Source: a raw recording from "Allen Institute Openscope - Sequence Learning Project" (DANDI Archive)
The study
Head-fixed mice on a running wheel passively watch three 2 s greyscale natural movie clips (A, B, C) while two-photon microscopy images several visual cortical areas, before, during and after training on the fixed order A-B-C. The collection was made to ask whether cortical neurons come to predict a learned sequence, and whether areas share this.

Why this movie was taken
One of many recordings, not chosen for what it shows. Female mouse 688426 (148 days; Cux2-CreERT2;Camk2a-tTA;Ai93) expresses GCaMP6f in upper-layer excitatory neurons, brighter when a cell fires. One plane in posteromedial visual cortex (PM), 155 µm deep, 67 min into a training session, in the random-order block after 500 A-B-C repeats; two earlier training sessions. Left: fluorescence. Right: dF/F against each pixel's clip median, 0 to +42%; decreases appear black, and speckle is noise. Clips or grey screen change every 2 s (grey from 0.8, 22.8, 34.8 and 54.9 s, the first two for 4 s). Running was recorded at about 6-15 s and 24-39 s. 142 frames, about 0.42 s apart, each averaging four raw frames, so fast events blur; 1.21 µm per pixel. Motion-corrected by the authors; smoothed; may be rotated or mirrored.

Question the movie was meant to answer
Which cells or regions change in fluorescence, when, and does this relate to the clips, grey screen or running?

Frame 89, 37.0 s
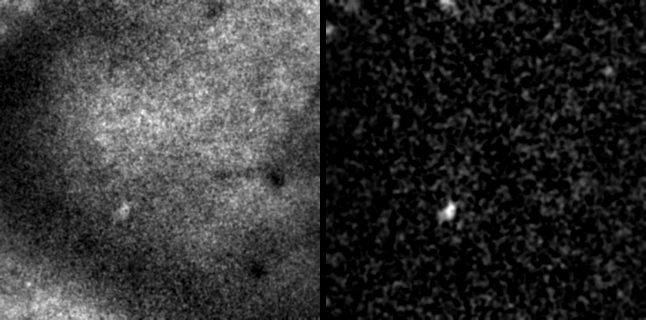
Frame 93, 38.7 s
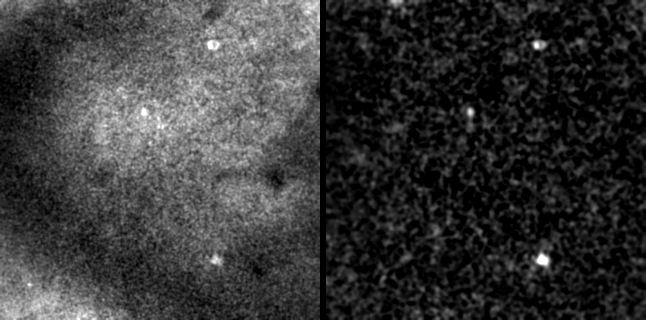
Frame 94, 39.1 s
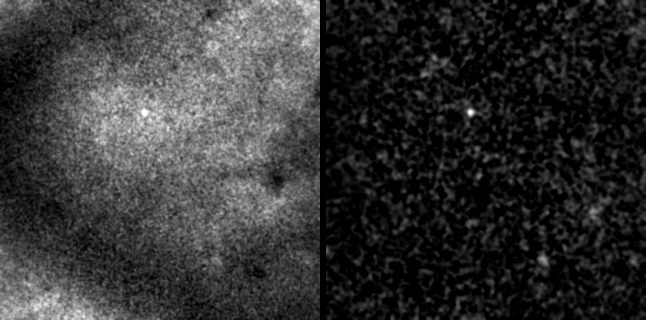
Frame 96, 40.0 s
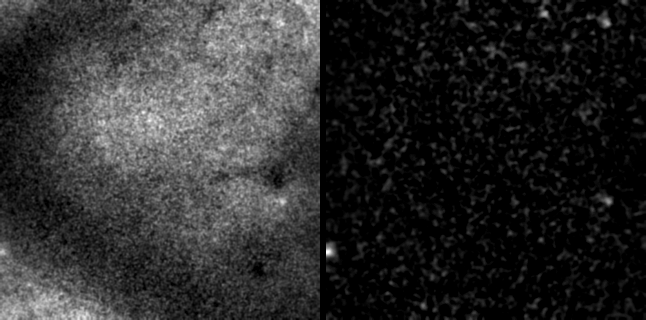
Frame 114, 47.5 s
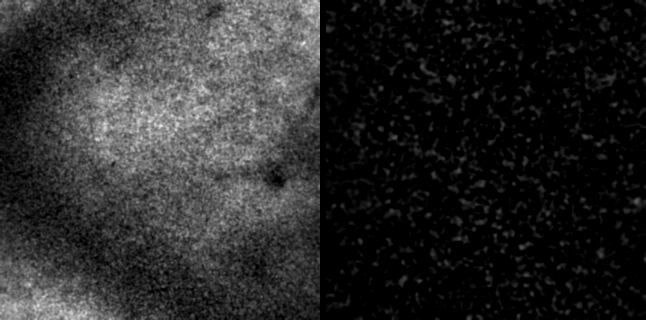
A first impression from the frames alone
A cell that may answer clip B only when clip A precedes it, as in the trained order. In the frames this cell is clearly up 0.7-1.2 s into the B shown from 38.8 s and 0.8-1.3 s into the B from 50.9 s. A faint, near-noise signal lies at the same place at 45.4 s in the B from 44.8 s. All three of these followed A, the learned transition. The four earlier showings of B (8.8, 14.8, 28.8, 32.8 s) followed C, and no signal was recorded there. Inference: the cell may combine the current clip with the learned or remembered predecessor, which would be a sequence-dependent response; the summary treated prediction as untested. Order is confounded with time and mostly with running. The B at 14.8 s was largely at rest and still did not recruit it, so rest alone is not an obvious explanation. Edge movement is a real alternative.

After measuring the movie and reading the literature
Clip B cell stronger late, cause unclear
One nerve cell at the picture's edge fired strongly in three late showings of a film clip and weakly or not at all in four earlier ones; the clip shown before differed, but so did time and the mouse's running, which changed many neighbouring cells more than the clip order did.

The tests that would settle this could not be run: no speed-matched A-B and C-B trials, pupil trace or pre-training recording is available, and the cell lies outside the same mouse's earlier movie. The test that could be run came out against the strict claim.

The cell is real. It lies half inside the field and brightens 0.6-1.1 s into clip B at 38.8, 44.8 and 50.9 s. The middle response, called near-noise by the first reader, is clear. Image shifts, focus and baseline do not explain it. But it also responds after C: 2 of 4 C-B trials exceed every non-B trial with three of three templates, including templates that avoid the trial being judged; one trial, at 14.8 s, is silent. The black floor of the dF/F display probably hid these. The cell is thus B-tuned, and stronger in the three A-B trials than in the four C-B trials (3 of 3 above 4 of 4, p = 0.057, the smallest possible).

Predecessor, time and running are aligned in this excerpt, so I asked what each does in 15 neighbours selective for A or C. Running against all rest, with clip and predecessor matched, changed 13 of 15: 11 up in running, 2 up at rest. Restricting to early rest, 8 of 15 still changed (6 and 2). Early against late rest changed 6, all falling. Changing predecessor at roughly matched state changed 2. State and time are therefore commoner influences here than predecessor. That either acts on this cell is inference, and only 2 of 15 neighbours share its sign.

Evidence for order remains. Six of nine B-selective cells separate A-B from C-B completely, five stronger after C and this one after A. Both the 14.8 s and 38.8 s trials lie near a running stop, yet they show opposite patterns. Running is given only in 3 s means, so these trials cannot be matched. Three days earlier, probable counterparts of C-preferring cells responded to A-B, one up to 20.7 and as low as 1.1, so A does not abolish their responses, though the context differed. The other random-order movies showed 0 of 5 B-selective cells with an order split, at low power.

The nearest opened paper, PMC8967903, reports positive and negative running modulation in PM. PMC10849505 found little evidence of order errors in trained V1. No source paper was found.

I put state at 55%, drift or variability 27%, a graded predecessor effect 12%, artefact 3% and a strict rule 3%.

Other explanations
1. Slow drift or trial variability, about 27%. For: every A-B trial is later than every C-B trial; at rest, 6 of 15 neighbours changed from early to late; with A before B on all 10 trials and mostly no running, one cell ranged 1.1-20.7. Against: all 6 drifting cells fell, whereas this cell rose.
2. Graded predecessor effect (A rather than C raises the response), about 12%. For: 6 of 9 B-selective cells separate A-B from C-B fully, 5 stronger after C and this 1 stronger after A; the 14.8/38.8 s contrast. Against: the same seven trials share time and state; only 2 of 15 A/C cells show a predecessor effect at matched state, 1 of 8 C cells, and that favours untrained A-C over trained B-C. Five probable same cells, mostly C-preferring here, responded to A-B three days earlier, in another context. Adaptation by C is not separable from learned order.
3. Edge motion, focus or bleaching, about 3%: contradicted by checks.
4. Strict 'B only after A', about 3%: 2 of 4 C-B trials respond.

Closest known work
Nearest: PMC8967903 (opened, passages): Allen two-photon data including PM; cells positively and negatively tuned to running, also for natural movies, PM net negative. Same: mixed-sign state modulation. Differs: no sequence training; here most selective cells preferred running. Left as new: only an unproven order effect in one cell.
PMC13082715 (opened, passages): stimulus-specific gain change with running; not clip order.
PMC10849505 (opened, passages): V1 L2/3 after ABCD training, little evidence of order errors; 250 ms gratings, other area.
PMC8397750 (opened, passages): timed V1 movie responses with variable gain; no order test.
PMC12803279 (not opened, abstract): global sequence context in V1.

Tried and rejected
Tests that could not be run: speed-matched A-B vs C-B, pupil, full frame rate, raw pixels beyond the 8 px crop, the pre-training session, and this cell in rec_16015390. Rejected: edge motion, focus, baseline; template circularity as the source of the difference; total silence after C. Weak points: a check prints 0.4 and a check 0.9 for the 14.8 s peak (different windows: 0.45-1.75 vs 0.25-1.95 s). Neighbours were selected on the same trials used for comparison; the index tallies are descriptive with 1-3 trials a side. Re-identification three days earlier is weaker at the upper-left (r 0.69-0.72). 
Raw-data handling: the dF/F panel clips decreases to black and hides weak events, which can account for reading C-B as silent. Averaging four frames lowers brief events but equally for both groups; cropping cuts the cell but is constant. Neither produces the A-B/C-B difference. The 59 s excerpt, however, creates the confound by holding C-B early and A-B late.

